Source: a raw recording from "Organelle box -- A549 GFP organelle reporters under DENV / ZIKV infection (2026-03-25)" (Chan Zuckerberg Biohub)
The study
Live A549 human lung adenocarcinoma cells, each well carrying one GFP-tagged organelle marker (NPM1, H2BC21, ACTB, SLC3A2 or G3BP1), were imaged in 3D every 6 h on a spinning-disk confocal, either uninfected (two wells) or infected with Dengue or Zika virus.

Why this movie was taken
It is one field of many in a systematic survey of organelle markers under infection, not chosen for what it shows. This is well D5, Zika virus; nine Zika fields were filmed with this marker and may overlap, so they are not independent replicates. Left panel: GFP-tagged G3BP1, a marker for stress granules. Right panel: label-free phase, one plane, reconstructed from brightfield. Four frames, at 0, 6, 12 and 18 h after the first frame; filming began a few hours after virus was added, exact delay and dose not given. 0.353 µm per pixel. GFP is a maximum projection that may not span the cells' whole depth, shown with gamma 0.7 and fixed contrast; the brightest parts can saturate. No bleaching, drift or focus correction was added. No channel reports which cells are infected. Cells can move, divide or detach unseen between frames.

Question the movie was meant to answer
Do the distribution and brightness of G3BP1, or the cells' appearance in phase, change over 18 h in a Zika-exposed well, and in which cells?

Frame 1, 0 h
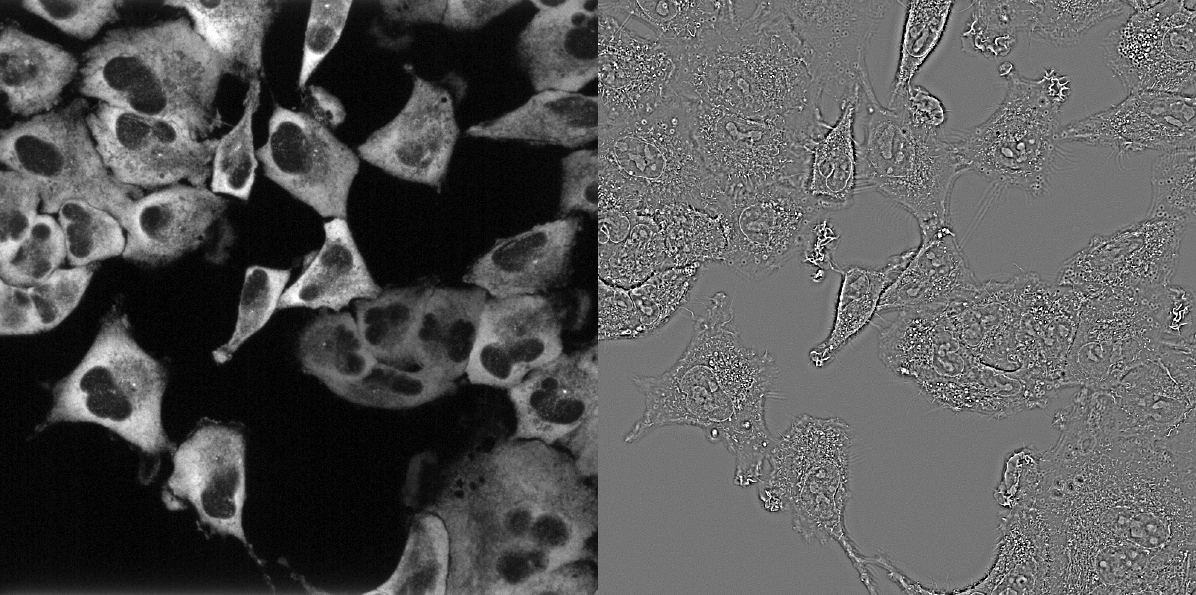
G3BP1 is a cytoplasmic RNA-binding protein in these A549 lung epithelial cells. From other work, when translation initiation stalls (for instance when PKR senses viral double-stranded RNA and phosphorylates eIF2α), mRNAs released from polysomes bind G3BP1, which condenses with them into stress granules. A549 cells can also activate RNase L, which gives smaller, rounder G3BP1-positive bodies that need neither PKR nor eIF2α phosphorylation (PMC7008361). Zika copies its RNA on remodelled ER membranes, and is reported to blunt granule assembly and to use G3BP1 for its own replication (PMC6613768). The movie therefore tests whether G3BP1 condenses, is redistributed or changes in amount, and whether cells deteriorate.

At this first time point the protein is mostly dispersed: GFP-G3BP1 fills the cytoplasm and is largely excluded from nuclei. A few cells carry one or several faint small puncta, far short of many bright granules. Cells in uninfected wells show similar lone puncta, so these are probably basal assemblies. Expression differs between neighbours, with the compact cluster near the centre dimmer than the spindle-shaped and triangular cells beside it, though cell thickness also affects this.

Most cells are spread and attached, with fine retraction fibres or filopodia and granular cytoplasm in phase. Several have lobed or multiple nuclei; uninfected cells do too, so this is probably a trait of the line rather than an early effect of virus.

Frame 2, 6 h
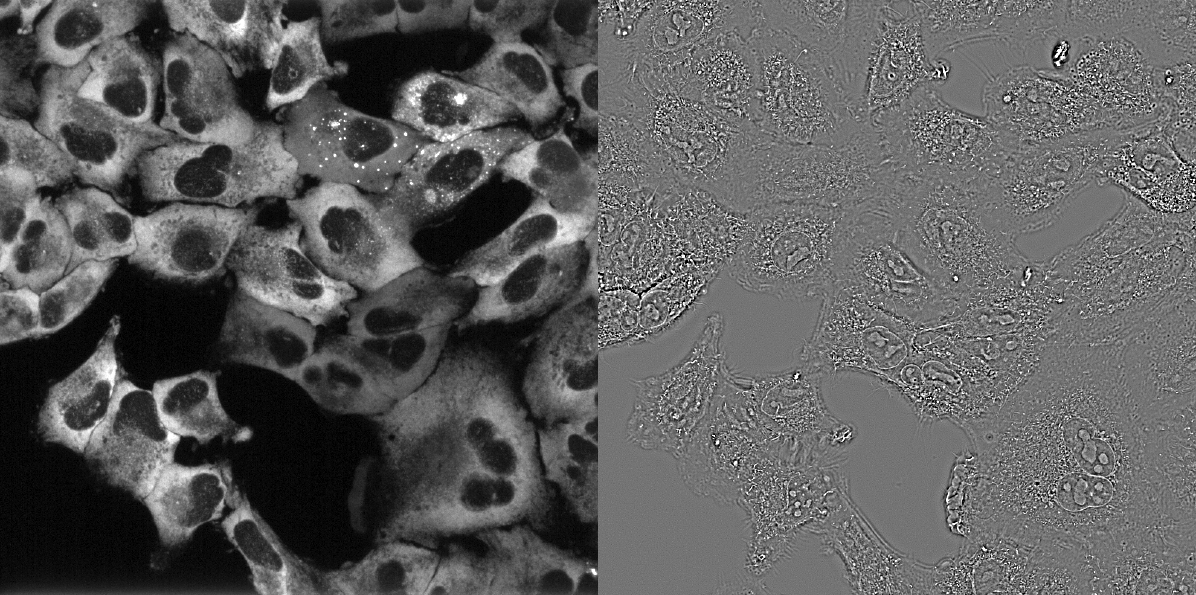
G3BP1 has condensed in a small group of neighbouring cells while remaining dispersed in most others. One cell holds many discrete, round cytoplasmic granules in an evenly dim cytoplasm, as expected if granules draw down the soluble pool, although it may simply express less. The cell beside it carries larger, irregular bright clumps near its nucleus, perhaps merged granules, and a third has many small puncta and one rounder, diffuse patch. A distant cell, only partly in the field, also holds a bright clump.

These could be stress granules, with viral RNA activating PKR and stalling translation a plausible cause, or the small round bodies that RNase L produces in A549 cells exposed to double-stranded RNA (PMC7008361); G3BP1 alone cannot separate them. Overexpression or imaging alone is unlikely, because uninfected cells carrying the same marker and filmed at the same intervals form no such granules. The clustering could reflect local virus spread, sister cells or chance. Diffuse G3BP1 elsewhere does not show those cells are uninfected, since Zika can suppress granules.

The granule-bearing cells remain spread and attached in phase, so condensation precedes any visible collapse. Across the field, cells have migrated and spread so that open space has roughly halved, which uninfected cells also do to varying degrees, and the dim cluster has loosened and extended; six-hour gaps make many identities uncertain.

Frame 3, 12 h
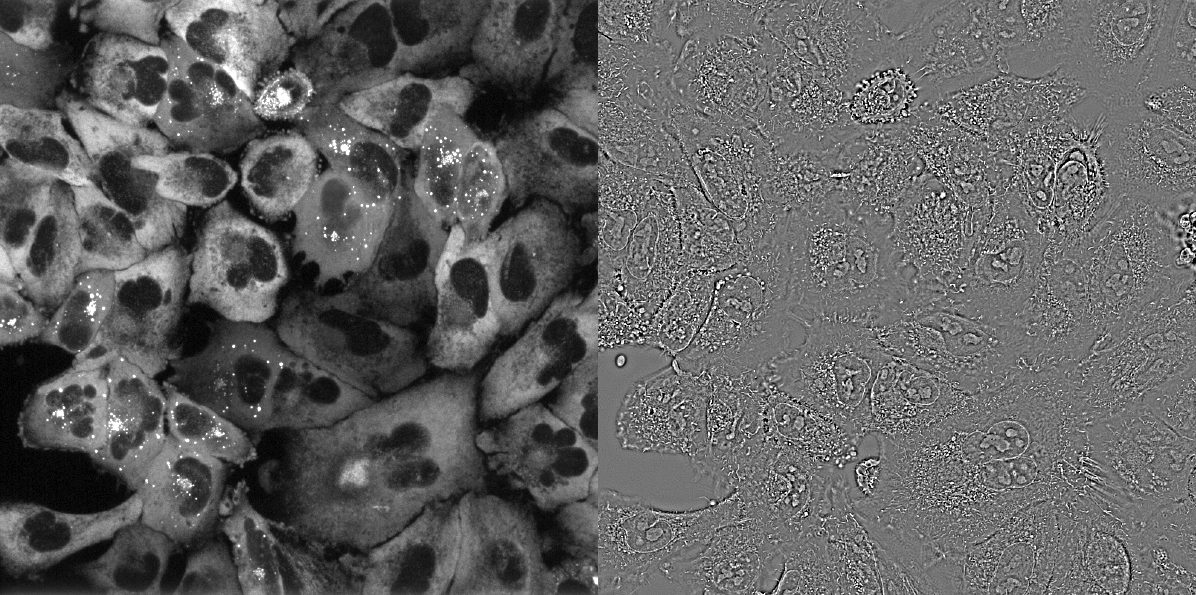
G3BP1 condensation now appears in a minority of cells across the field, and bright puncta have roughly tripled since 6 h. Several neighbours at the lower-left gap, diffuse at 6 h, now appear to hold bright granules, as do members of the formerly dim group and cells near the original focus. Other Zika fields of this well show the same rise, while uninfected wells stay diffuse, so ordinary culture or imaging stress is an unlikely cause. Staggered onset fits cells crossing a threshold at different times, probably as viral RNA accumulates; in other work on A549 cells, Zika raises eIF2α phosphorylation late, through PKR (PMC10653888). The separate new foci weaken the idea of one local cause.

Many granules gather beside the nucleus, with others scattered outward; microtubule transport and fusion could produce this, and Zika's ER replication sites lie in the same region, but no marker tests either. The large multinucleate cell shows only a diffuse juxtanuclear patch, not clear granules. One member of the dim group without clear granules has a few small round compartments that exclude G3BP1, either micronuclei or early vacuoles.

Two granule-bearing cells have contracted, with beaded or spiny margins in phase, possibly from injury. Most granule-bearing cells stay spread, and a cell with diffuse G3BP1 also has a rounded outline, so condensation does not predict collapse. Neighbours have largely closed the gaps, as uninfected cells are also doing.

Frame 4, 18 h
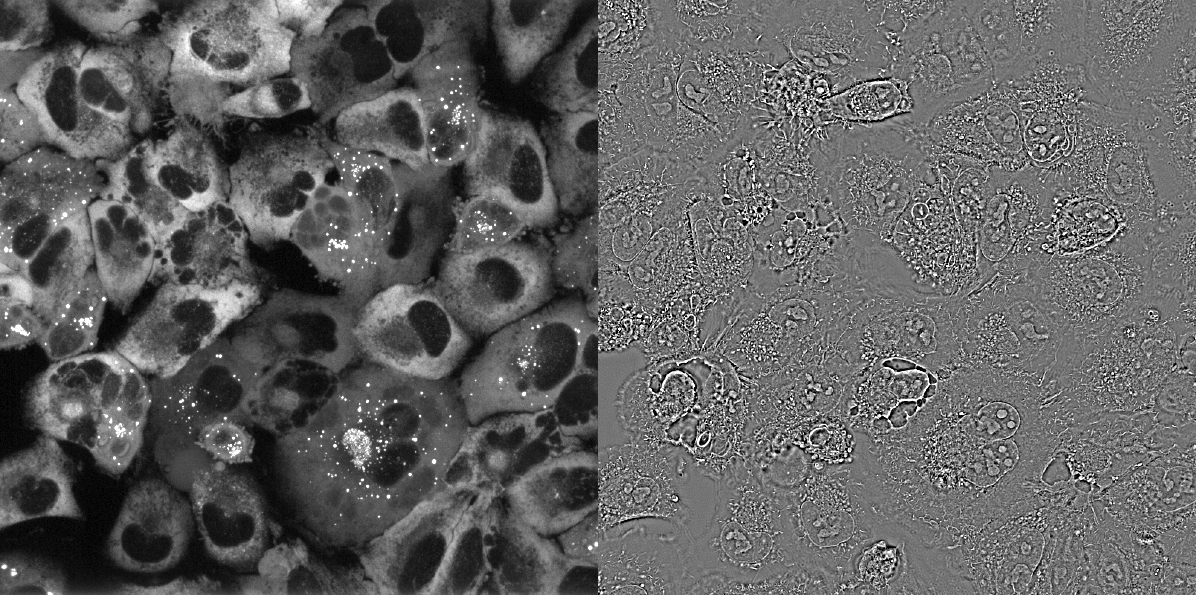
Two responses are now visible: G3BP1 condensation continues, and several cells become heavily vacuolated. The large multinucleate cell, which had only a diffuse patch at 12 h, now holds many granules scattered through its cytoplasm and packed where that patch lay, so the patch was probably an early stage of assembly. Its brighter cytoplasm dims somewhat while the total signal within its outline stays about the same, as expected if existing G3BP1 moves into granules. Cells near the left edge also carry granules, but fewer remain in the lower-left group and near the earlier contracted cell. Granules there may have dissolved, or the cells moved or detached. Across the field bright puncta still increase, by about half since 12 h.

Several cells have filled with rounded compartments that exclude G3BP1 and have sharp borders in phase; uninfected cells show nothing this extensive. In other work Zika swells the ER into large vacuoles in paraptosis-like death (reviewed in PMC6971992), a plausible cause here, though endosomal swelling or general injury could look similar. Most of these cells keep G3BP1 diffuse, some with a juxtanuclear patch. At lower left a vacuolated cell with such a patch abuts or overlaps a granule-bearing one, so it is unclear whether one cell has both features. A granule-bearing cell near the original focus also holds a cluster of rounded compartments, which may be vacuoles or a fragmented nucleus. Vacuolation therefore does not require visible granules, and absence of granules does not mean a cell is healthy. A few cells have contracted, but the sheet as a whole still covers the field as it did at 12 h.

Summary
G3BP1 is a soluble RNA-binding protein that condenses with untranslated mRNA when translation initiation stalls; in other work, sensing of viral RNA by PKR can trigger this, and RNase L activation gives small, round G3BP1 bodies by a separate route (PMC7008361). At 0 h, G3BP1 was dispersed through the cytoplasm of most cells, with only faint puncta in a few. By 6 h, three neighbouring cells and one distant cell held granules or clumps. By 12 h, granules had appeared in separate groups across the field, often concentrated beside nuclei. By 18 h, the large multinucleate cell had assembled many granules, while fewer remained in the lower-left group. Several other cells had filled with vacuoles that excluded G3BP1, mostly without granules. Cells meanwhile spread and closed most gaps by 12 h, and coverage then held although a few cells contracted. Uninfected wells closed gaps to varying degrees but formed no granules and showed no such vacuolation. Staggered condensation followed by vacuolation fits infection advancing at different rates, with Zika-driven ER swelling a possible source of the vacuoles. Neither infection nor translation was measured in individual cells, so that link remains an inference.

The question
Largely answered at the level of the well, not of single cells. G3BP1 distribution changes clearly: nearly all diffuse at 0 h, granular in a few cells at 6 h, and granular in a scattered minority at 12 and 18 h. Bright puncta in this field number about 12, 30, 104 and 159. Two other Zika fields of the same well rise similarly, to about 150 and 170, whereas three uninfected fields from two wells never exceed about 10. Only one Zika well was filmed, so its fields are not independent replicates. Local brightness rises in granules, some saturated. Mean brightness of the cell-covered area falls by about an eighth, against small changes either way in uninfected fields; spreading and cell thickness could explain this, so a change in total G3BP1 is not established. Phase shows occasional contracted cells at 12 h and marked vacuolation at 18 h, mostly in cells with diffuse G3BP1. The comparison ties both changes to the Zika-exposed well, but the movie cannot say which cells are infected or whether Zika acts directly. Six-hour gaps make many identities uncertain.

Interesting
1. Granules and vacuoles mostly occupy different cells at 18 h. Zika may suppress granules in heavily infected cells that later vacuolate, or granules may dissolve first. The separation is moderately sure, its cause unsure, and one or two cells may have both. Faster imaging followed by viral envelope and dsRNA staining, with an ER marker, would test it.

2. A diffuse juxtanuclear G3BP1 patch preceded granules in the large cell (12 to 18 h), and similar patches sit in some vacuolated cells at 18 h. These could be granule precursors or G3BP1 near viral replication sites, although G3BP1 did not concentrate at Zika replication sites in RNase L-knockout A549 cells (PMC10830107). The patches are visible; their identity is a guess. Staining for dsRNA, NS3 and TIA-1 would help. Whether the granules are stress granules or RNase L bodies is also open; RNase L- or PKR-knockout cells would separate these.

3. Several granule-rich cells have dim, smooth cytoplasm (6 to 18 h). In the large cell, total signal stayed about the same as granules formed and its brighter cytoplasm dimmed, which favours G3BP1 being drawn into granules there; reduced synthesis or low expression could explain other cells. Confidence is low to moderate. Unsaturated integrated intensity in tracked cells, with puromycin labelling of translation, would distinguish them.

